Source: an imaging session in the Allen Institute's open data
# VGLUT3-lineage cells in motor cortex surge together as a mouse starts licking for water

In this session a mouse was meant to earn water by raising the activity of one neuron in its motor cortex. It succeeded on 174 of 180 trials, yet the chosen neuron was nearly silent. The cell's resting glow was enough to drive the apparatus, so water simply approached the mouse every 12 seconds or so.

Nine of the 28 recorded cells behaved almost as one. They surged together every few seconds while the mouse had nothing to do. During the task they rose as the tongue went out, peaked around the arrival of water, and fell while the mouse was still drinking hard. Around them, a few individual cells favoured the starting tone, the first lick or the drinking itself.

## The cells and the experiment

The calcium indicator, XCaMP-G, was confined to cells that express, or once expressed, Slc17a8, the gene for the glutamate transporter VGLUT3. From other work, this gene marks an unusual kind of inhibitory neuron. These cells contain the peptide cholecystokinin (CCK), often wrap their terminals around the bodies of pyramidal cells, and in the hippocampus release glutamate along with GABA. The gene also marks some deep pyramidal cells of the neocortex (Pelkey and colleagues, eLife, 2020).

The imaged plane lay 150 micrometres deep in primary motor cortex, around the top of layer 2/3. Interneurons are the likeliest source of signals at this depth, but their identity was not confirmed, and some could be dendrites of deeper cells. "Cell" here means one of 28 spots picked by the experimenter, two pairs of which probably overlap. Activity is given as the percentage rise in a cell's brightness above its baseline.

The mouse, a male of three and a half months, was head-fixed and imaged 58 times a second, for 104 seconds at rest and then 37 minutes in the task. Each trial began with the spout withdrawing, followed three quarters of a second later by a brief tone. The spout then travelled 7 mm toward the mouth, at a speed set by the brightness of one "conditioned" cell. If it arrived within 10 seconds, a lick released water.

The trip took a median of 6.7 seconds. The mouse typically reached out its tongue and made its first lick when the spout was still 1.2 mm short, 0.9 seconds before the water. Its earlier training is not documented, although it licked ahead of the water from the first trial. It sat in a tube, and neither body movement nor pupil size was available.

## Nine cells share one signal

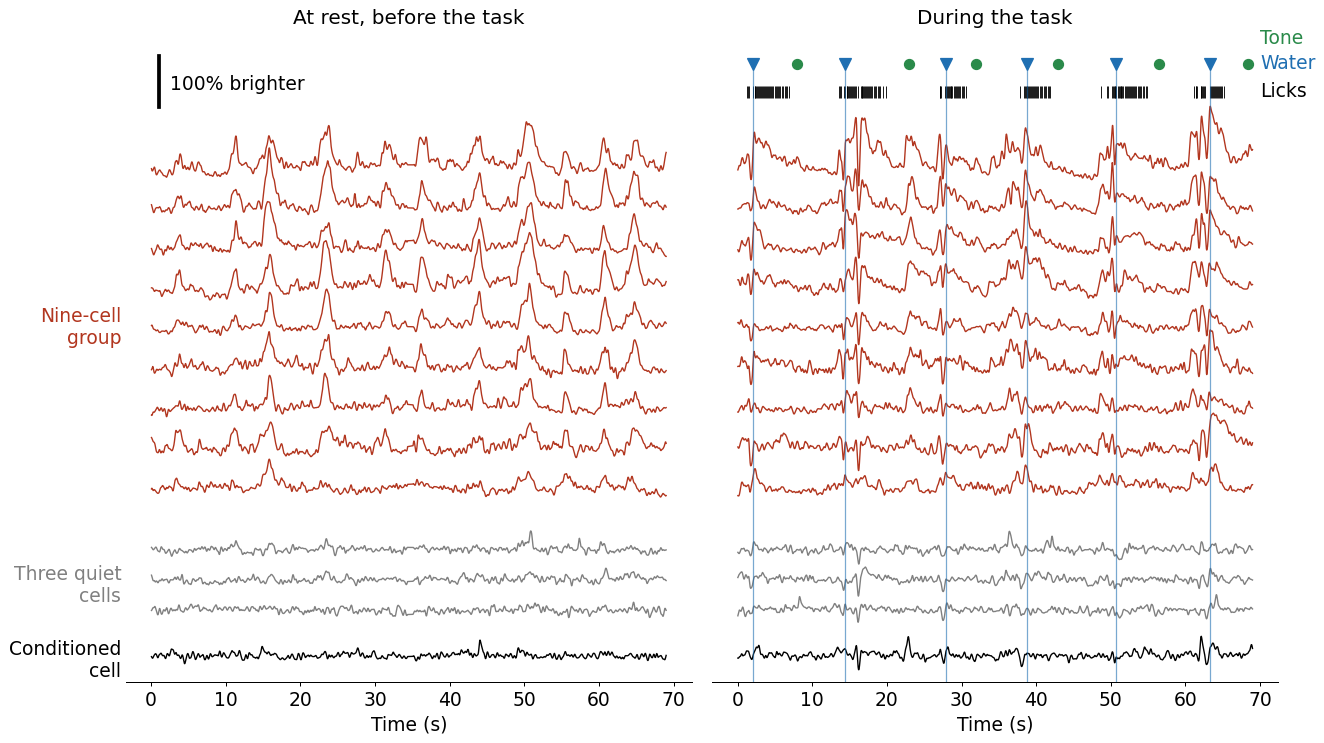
At rest, the nine cells produced 16 joint surges, separated by 4 to 11 seconds. A typical surge raised their brightness by 50% and lasted 1.2 seconds at half height. Eight of the nine took part in virtually every surge, and the ninth in 11. Pairs within this group had a median correlation of 0.80. The figure was 0.27 among the other 19 cells, and no more than 0.05 when the traces were slid apart in time. The group has no sharp edge, and several other cells followed it more loosely.

The task changed when the surges came but hardly changed who took part. The same nine cells remained the most tightly coupled, at 0.65. Across all 28 cells, the size of a cell's resting surge predicted the size of its rise around the water with a correlation of 0.86.

Stray light from surrounding tissue can make cells look alike, and it probably contributes here. Five of the quietest cells rose by 8% during the resting surges. But that is a sixth of the group's rise, and discounting their signal still left the group correlated at 0.63. Nor are the nine repeated measurements of one spot. They had independent measurement noise and differed from each other during drinking, and what looked like a passing shadow dimmed three of them while largely sparing the other six. Some could still be branches of the same neuron.

The probable mechanism is a strong common input tied to arousal or movement. In visual cortex, the Sncg class of interneurons, which includes CCK cells, is more active during running. Across interneuron types, such state dependence goes with the expression of excitatory acetylcholine receptors (Bugeon and colleagues, Nature, 2022). A reasonable guess is that each resting surge accompanies a fidget or a moment of alertness. The evidence here is slight: away from licking, the brain was displaced sideways in 44% of samples taken during surges and 34% of those taken between them.

## Busy cells sit beside nearly silent ones

The population was far from uniformly sparse. Each group member produced 6 to 13 events a minute, counting rises of more than 30%, and spent 19 to 44% of the task more than 20% above baseline. Its events were broad, about a second wide. The six quietest cells produced only 0.3 to 1.2 events a minute and spent about 2% of the time or less at that level. Two further cells had a different style, with sharp half-second events that occasionally more than doubled their brightness.

Broad, frequent swells are what a continuously firing interneuron would produce as its rate rises and falls. Sharp, isolated events look more like bursts in an otherwise silent cell or dendrite. The genetic label may therefore cover more than one cell type. Because the cells were picked by hand, these proportions describe only this sample.

## The surge builds until water arrives

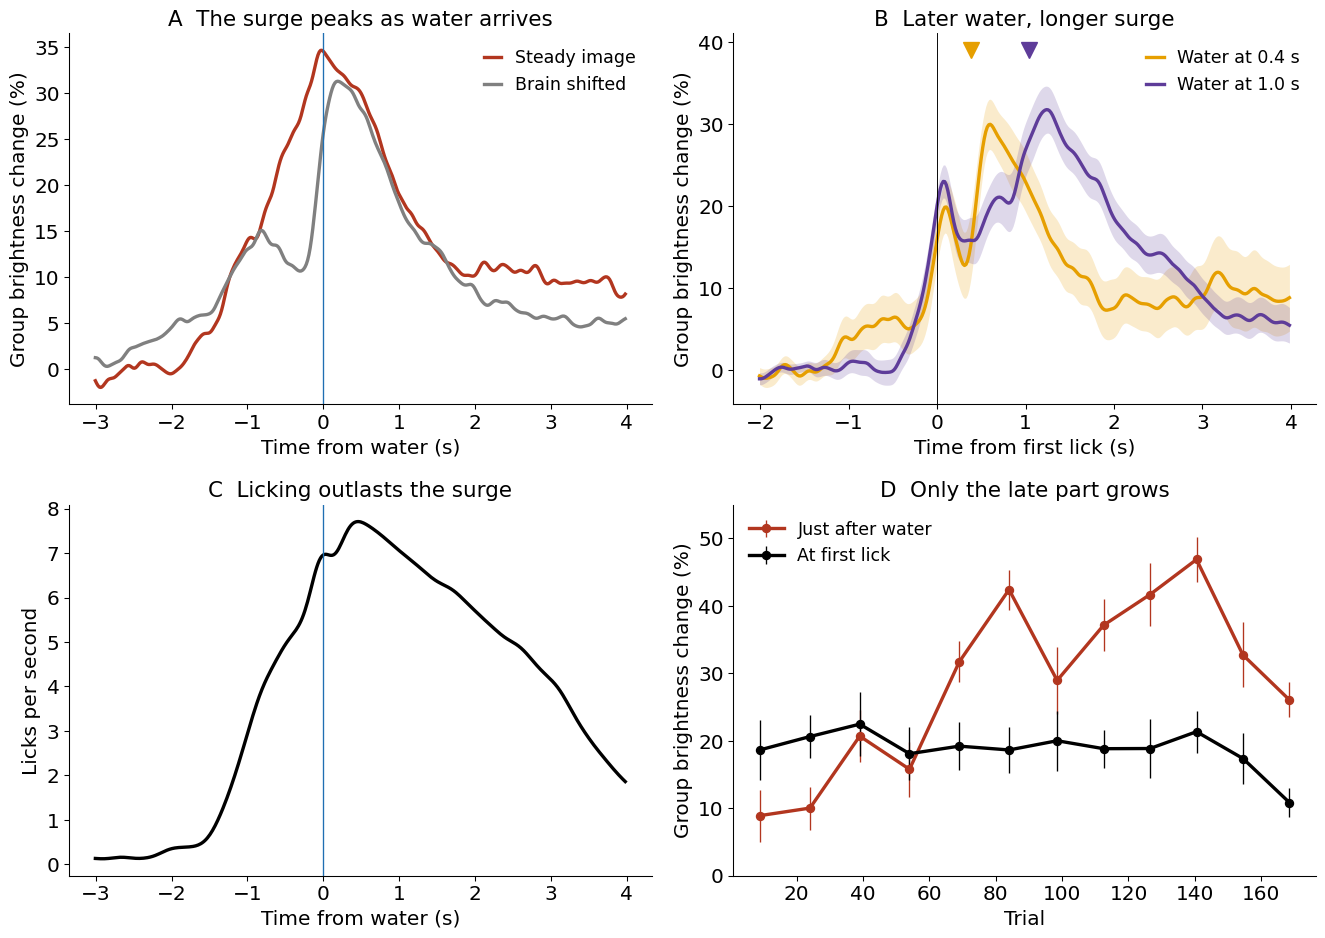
While the spout was on its way, the group was mostly quiet. It was surging for 13% of the waiting time, compared with 29% of the time at rest. It began to rise about 0.3 seconds before the tongue first touched the spout. Licks into the air went undetected, so this does not show that the cells lead the movement.

Just after the water, the group stood 28% above its waiting level, and it exceeded 10% on 83% of rewarded trials. In all, 16 of the 28 cells rose by more than 10%. Ten more rose slightly, some perhaps through stray light alone.

At first sight this looks like a response to reward, because on many trials the signal jumps just as water comes. That jump is largely mechanical. On 98 of the 174 rewarded trials, the brain appears to have moved briefly out of focus as the tongue reached out. Such shifts lasted about a third of a second and dimmed 25 of the 28 cells. Their ending mimics a sudden response (panel A, grey). On the 36 trials with the steadiest image, the group climbed smoothly to 35% at the moment of water and rose no further (panel A, red). These shifts therefore hide part of the surge.

The surge's end followed the water, or the spout's arrival a tenth of a second earlier. When water came 0.4 seconds after the first lick, the surge had fallen to half by 1.4 seconds. When it came after 1.0 seconds, the surge lasted until 2.2 seconds (panel B). This link was clear only after the first 50 or so trials. Licking went on well beyond the surge (panel C). Two seconds after the water, the group had lost 70% of its rise while the tongue had slowed only from 7.3 to 5.7 licks a second. Even on 38 trials in which licking did not slow, the group fell from 32% to 11%.

So the group does not simply count licks. Tone, licks and water together predicted only a quarter of its fluctuations in held-out trials. About a quarter of the task's surges came more than a second from any lick and were as large as the rest, but for nearly all of these the spout was too far away to register one. Better evidence comes from the last ten rewards, when the mouse broke off drinking early and the group often surged again. Three seconds after the water it averaged 28%, against 5% on earlier trials, although the spout was at the mouth and mostly untouched.

The approaching spout was not sufficient by itself. On the last five trials it stopped about 1 mm short, the mouse never touched it, and the group stayed near baseline during the approach. By then, however, the mouse typically waited until it was 0.2 mm away.

One reading is that these cells follow bouts of effort or excitement, such as going for the water, and relax once drinking becomes routine. Another interneuron class, the VIP cells, is known to respond to reward and punishment across the cortex, partly in step with arousal (Szadai and colleagues, eLife, 2022). The present group may draw on similar inputs, but it is already close to its peak before the reward. Water was never withheld after a completed trial, so expectation and movement cannot be separated.

## The late part of the surge grows through the session

The group's rise just after water nearly tripled, from 14% over the first 50 rewarded trials to 41% over the 101st to 150th (panel D). All nine cells shared the increase. It then sank to 26% over the last 14 rewards, as drinking waned. Part of the growth reflects a calmer wait, since surges filled 21% of the waiting time early and 8% later. But the level reached after water also doubled in its own right, because the surge became both taller and later. With focus shifts set aside, its crest grew by about half, and moved from 0.4 seconds before the water to 0.1 seconds after it.

The growth was specific. Between the same early and later blocks, the rise at the first lick stayed at 21% and 20%. Surges away from licking stayed at 34% and 36%, and the group's average baseline changed by less than 3%. A general change in the indicator or the imaging is therefore unlikely. The growth persisted among trials of similar length, and among the few with a steady image, where it went from 19% to 45%.

The mouse's behaviour did change. Licking just after water quickened from 6.9 to 7.5 a second, and focus shifts became more common, from 40% of trials to 70%. A plausible guess is that the mouse settled into waiting still and then going for the spout more forcefully, and that the cells followed. Stronger synapses onto the group could produce the same result, but nothing here requires them.

## The tone reaches these cells within tens of milliseconds

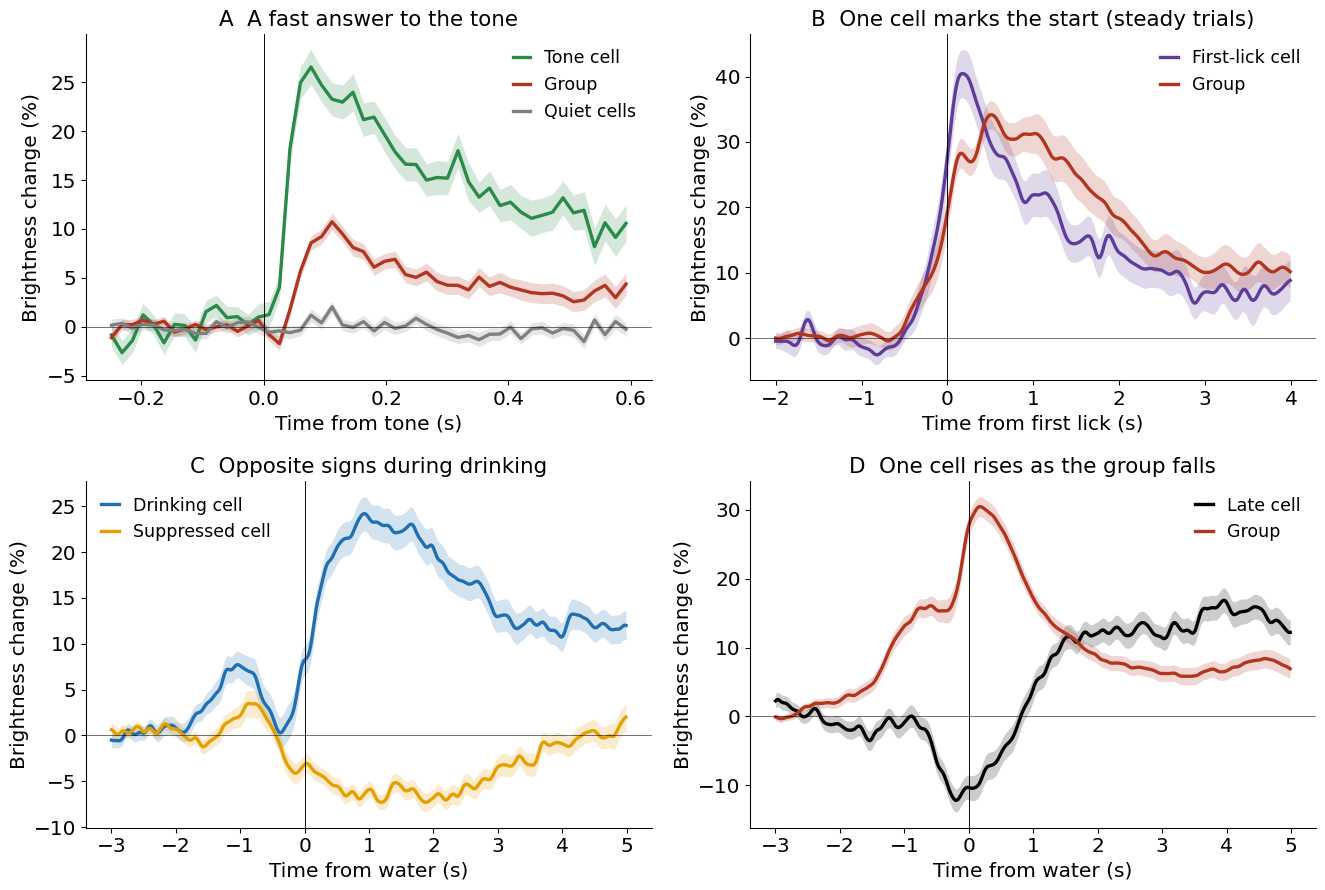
Fifteen of the 28 cells responded to the starting tone beyond chance, and none was reliably suppressed. One stood out (panel A). It reached half of its response about 35 milliseconds after the tone began, peaked at 27%, and rose on 90% of trials. The group followed with an 11% peak, half complete at about 55 milliseconds. These times are uncertain by roughly 20 milliseconds. The quiet cells barely changed, which argues against stray light or a jolt of the whole image.

The tone cell gave no comparable quick response when the spout began to withdraw or the water valve opened. Its response did not wear off, measuring about the same in the last third of the session as in the first. It even persisted on four of the final five trials, when the mouse no longer touched the spout.

Such speed has a known route. Signals evoked by an auditory go cue travel from the midbrain through the thalamus and reach frontal motor cortex in about 25 milliseconds (Inagaki and colleagues, Cell, 2022). The tone cell may sit close to that input. The spout was out of range when the tone sounded, so a lick into the air or a small startle cannot be excluded. Two thirds of the large surges without a recorded lick came within two seconds of a tone, twice the chance level. About half were already under way before it sounded, so the withdrawing spout may also rouse the group.

## A few cells divide up the act of drinking

One cell marked the start of licking (panel B). It rose by 36% around the first lick and did so on 97% of rewarded trials. It peaked 0.1 to 0.4 seconds after contact, however late the water came. This cell was one of three that brightened when the focus shifted, but its rise was still 34% on steady trials. Its response to the first lick was the same size early and later in the session. It began to rise at the same moment as the group, but peaked and faded sooner.

Another cell favoured drinking itself (panel C). It remained 18% above its waiting level 1.5 to 3 seconds after the water. Two group members stayed just as high, but unlike them this cell rose only 4% during surges away from licking. Two other cells, one of which is shown, fell by 6% during drinking. Changes that small could partly reflect a sustained shift of the brain.

The oddest cell was the only one with essentially no moment-to-moment correlation with the group (panel D). It dipped while the group peaked, then climbed by 22% from that trough over the next few seconds, rising on 86% of rewarded trials. On steady trials the climb was 14%. It did something similar at rest, rising after 12 of the 16 surges with a lag near 1.7 seconds. Inhibition by the group, followed by release, would explain this. Against that idea, the cell rose after only 56% of the task's surges away from licking, which is about chance. It may instead be driven by the end of a movement.

Together these cells suggest that a broad shared drive is overlaid with more specific inputs about sound, movement onset and consumption. Each preference rests on one or two cells, and they overlap: the tone cell also rose by 22% around the water, and the drinking cell by 14% at the tone.

## The conditioned cell only appeared to learn

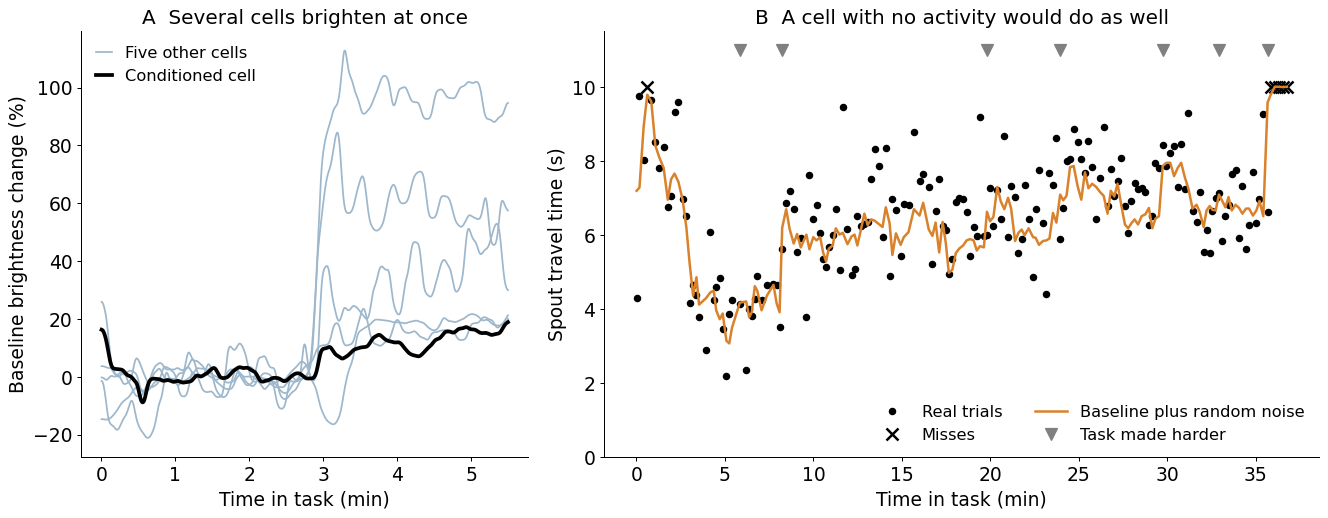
When the conditioned cell is a layer 2/3 pyramidal neuron, mice learn within minutes to raise its activity, more than that of its neighbours (Daie and colleagues, bioRxiv preprint, 2026). This session seemed to agree. About three minutes in, with the settings unchanged, the spout's travel time halved from 8.1 to 4.2 seconds.

But the conditioned cell was among the quietest in the field. About 90% of its frame-to-frame variance was measurement noise, compared with 28 to 69% in the group. The improvement coincided with a 13% rise in its baseline, which merely restored the brightness it had shown before the task. At about the same time, five other cells brightened by 18 to 95% and stayed that way (panel A). The likely cause is a shadow, perhaps a bubble, leaving the light path.

From then on the cell's baseline lay above the level needed to move the spout, and 80% of all frames pushed the spout forward. The baseline crept up another 13% by the end, much as in the other quiet cells. An imitation cell with the same slow baseline and only random noise would have earned about 176 rewards, against the real 174. It also reproduces the early speed-up and the slowdowns that followed as the experimenter made the task harder in seven steps (panel B). The five closing misses came just after the last of these steps.

The real cell was dimmer while it controlled the spout than in the three seconds afterwards, at 3.6% against 5.7%. One result does point toward learning: its rise in the last second before water grew from 0.5% to 4.5% over the session. That is small, however, and it parallels the growth of the shared surge. A slow change in steady firing cannot be wholly excluded. The session gives no good evidence that the mouse controlled this cell, and no evidence that such cells cannot be controlled, because success hardly ever required it.

## What this suggests about the circuit

In this one mouse, a third of the sampled VGLUT3-lineage cells carried nearly the same signal. It was present before the task began, was recruited as the mouse went for water, and grew over most of the session. If these are CCK interneurons, they would deliver a coordinated second or two of inhibition to nearby pyramidal cells as an action gets under way, then ease off once it becomes rhythmic. That role is a guess, since their targets were not recorded.

The synchrony also suggests a prediction. A mouse asked to drive one of the nine should find it easy, because a movement or a moment of alertness would probably do. It should find it much harder to drive that cell without the other eight.

